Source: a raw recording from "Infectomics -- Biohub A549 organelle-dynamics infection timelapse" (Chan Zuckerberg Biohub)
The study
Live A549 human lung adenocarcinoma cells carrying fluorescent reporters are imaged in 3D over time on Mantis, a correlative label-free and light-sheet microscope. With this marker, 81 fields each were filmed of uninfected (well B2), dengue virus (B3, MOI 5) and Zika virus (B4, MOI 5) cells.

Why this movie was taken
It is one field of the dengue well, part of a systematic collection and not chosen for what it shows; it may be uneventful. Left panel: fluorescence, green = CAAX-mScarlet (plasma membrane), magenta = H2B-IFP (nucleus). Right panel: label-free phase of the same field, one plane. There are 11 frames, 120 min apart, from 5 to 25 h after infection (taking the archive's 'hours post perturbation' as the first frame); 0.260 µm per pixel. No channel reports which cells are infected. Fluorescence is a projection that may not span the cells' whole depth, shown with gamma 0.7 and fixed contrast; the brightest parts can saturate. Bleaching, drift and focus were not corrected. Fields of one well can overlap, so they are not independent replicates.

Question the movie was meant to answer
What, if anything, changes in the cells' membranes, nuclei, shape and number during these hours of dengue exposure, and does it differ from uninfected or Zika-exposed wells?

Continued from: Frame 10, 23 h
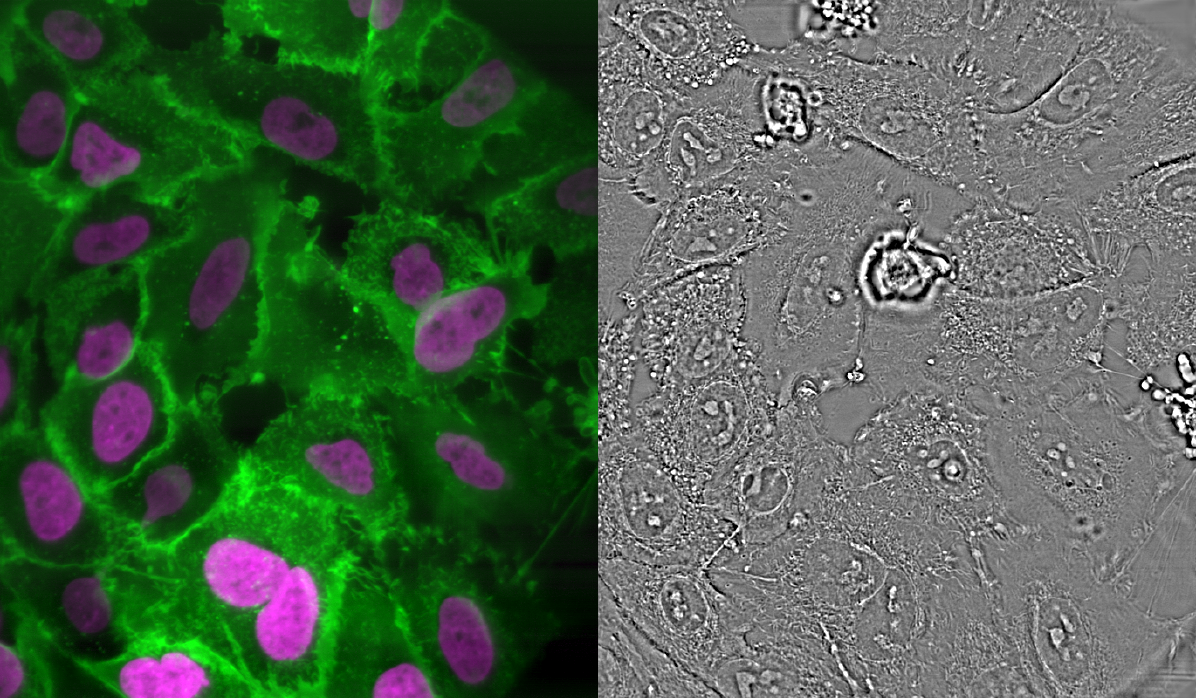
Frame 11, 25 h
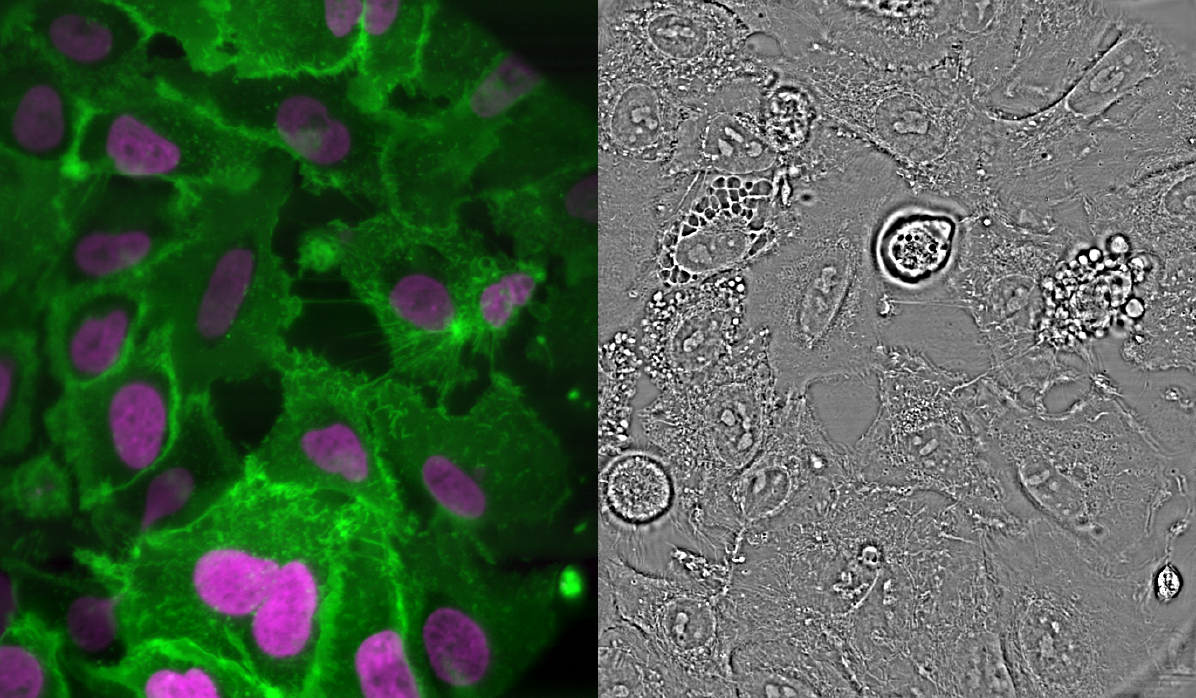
Death has reached the large kidney-nucleus cell that led the repair at 23 h. It has contracted into grape-like blebs, and its H2B-marked nucleus, still visible this time, has shrunk from about 330 µm² at 21 h to about 130 µm² and become lobed. Without a mitotic plate or daughters, this strengthens the case for apoptosis. The lamella has gone, reopening bare substrate crossed by CAAX-marked retraction fibres, so the earlier repolarization may partly have been pre-death contraction. The lower right neighbour spreads a ridged lamella towards the damage, so survivors still migrate.

Within two hours, a cell at the upper left has filled with a honeycomb of large vacuoles around an intact nucleus. Swollen ER or endosomes could produce this; the related Zika virus makes ER-derived vacuoles in other work (PMC6971992), but neither origin nor infection is shown.

At the left margin, another cell has rounded smoothly over radiating fibres. Its flat nucleus has gone, leaving only a faint streak of H2B in the projection; without blebs, mitosis with chromatin mostly out of depth is plausible. Stress is appearing late but unevenly, and only control wells can link it to dengue.

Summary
A549 cells balance adhesion, crawling and division, so losing a neighbour frees others to spread. From 5 to 15 h the system built a sheet: ruffling cells entered open substrate, probable daughter pairs at 7, 9 and 13 h flattened into place, and the upper binucleate giant extended a lamella until CAAX-marked borders met around it. From 15 to 19 h the sheet rearranged, with cells exchanging contacts, retracting tails and rotating nuclei, probably under actomyosin tension.

At 21 h the upper giant and a smaller cell collapsed into blebbing clusters, leaving retraction fibres on roughly 1,300 µm² of bare substrate. They became compact bodies without visible daughters by 23 h, when two more clusters appeared, and at 25 h a cell beside the gap blebbed around a shrunken nucleus. Apoptosis is the likeliest reading, though no death marker was used. Survivors kept spreading into the damage, but gaps remained. One cell filled with large vacuoles and another rounded, perhaps to divide.

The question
The movie answers this partly. Until 19 h the cells spread and probably divided, nuclei stayed largely intact, and no death was evident (5, 11 and 15 h frames). At 21–25 h several cells rounded, blebbed or lost their flat nucleus from the projection, and the sheet reopened. Nuclei in view rose until about 11 h, then levelled off, but cells also entered and left the field, so net number is uncertain. H2B dimming is not a dengue effect: it occurs in every well sampled, as bleaching would.

Comparison fields sharpen this without settling it. A second dengue field shows two blebbing cells with shrunken or fragmented H2B between 19 and 25 h. One Zika field shows a shrunken, bright-nucleus body at 19 h and a blebbing cell with fragmented H2B at 25 h. Two uninfected fields kept filling in and dividing; one cell turned bubbly briefly at 15 h, but none became a blebbing cluster with a lost or fragmented nucleus. Late death therefore looks associated with virus exposure, and phototoxicity alone is less likely. With one well per condition, few fields, differing cell density and no infection reporter, dengue cannot be named as the cause, and dengue and Zika cannot be separated.

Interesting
1. *The upper binucleate giant died among the first, while the lower giant survived.* Ploidy, infection load or chance could explain this; confidence is high for the collapse, low for any cause. Score death against nuclear number and H2B content across all wells, then stain for dengue envelope or NS3 and cleaved caspase-3.

2. *One cell near the gap held a honeycomb of vacuoles around an intact nucleus at 25 h, absent two hours before.* It could reflect ER dilation (paraptosis-like, as reported for Zika virus, PMC6971992), swollen endosomes or macropinosomes. I am sure of the vacuoles, unsure of their origin. ER and LAMP1 markers, a dextran uptake assay and dsRNA staining would separate these.

3. *Several losses lay near one another, and a cell bordering the first gap died after starting to fill it.* Death might spread through cytokines, local infection or lost adhesion; or neighbours may simply share exposure. Confidence is low, with few events. Compare death positions with random expectation in all three wells, image at minute intervals, and test caspase or JAK inhibitors.

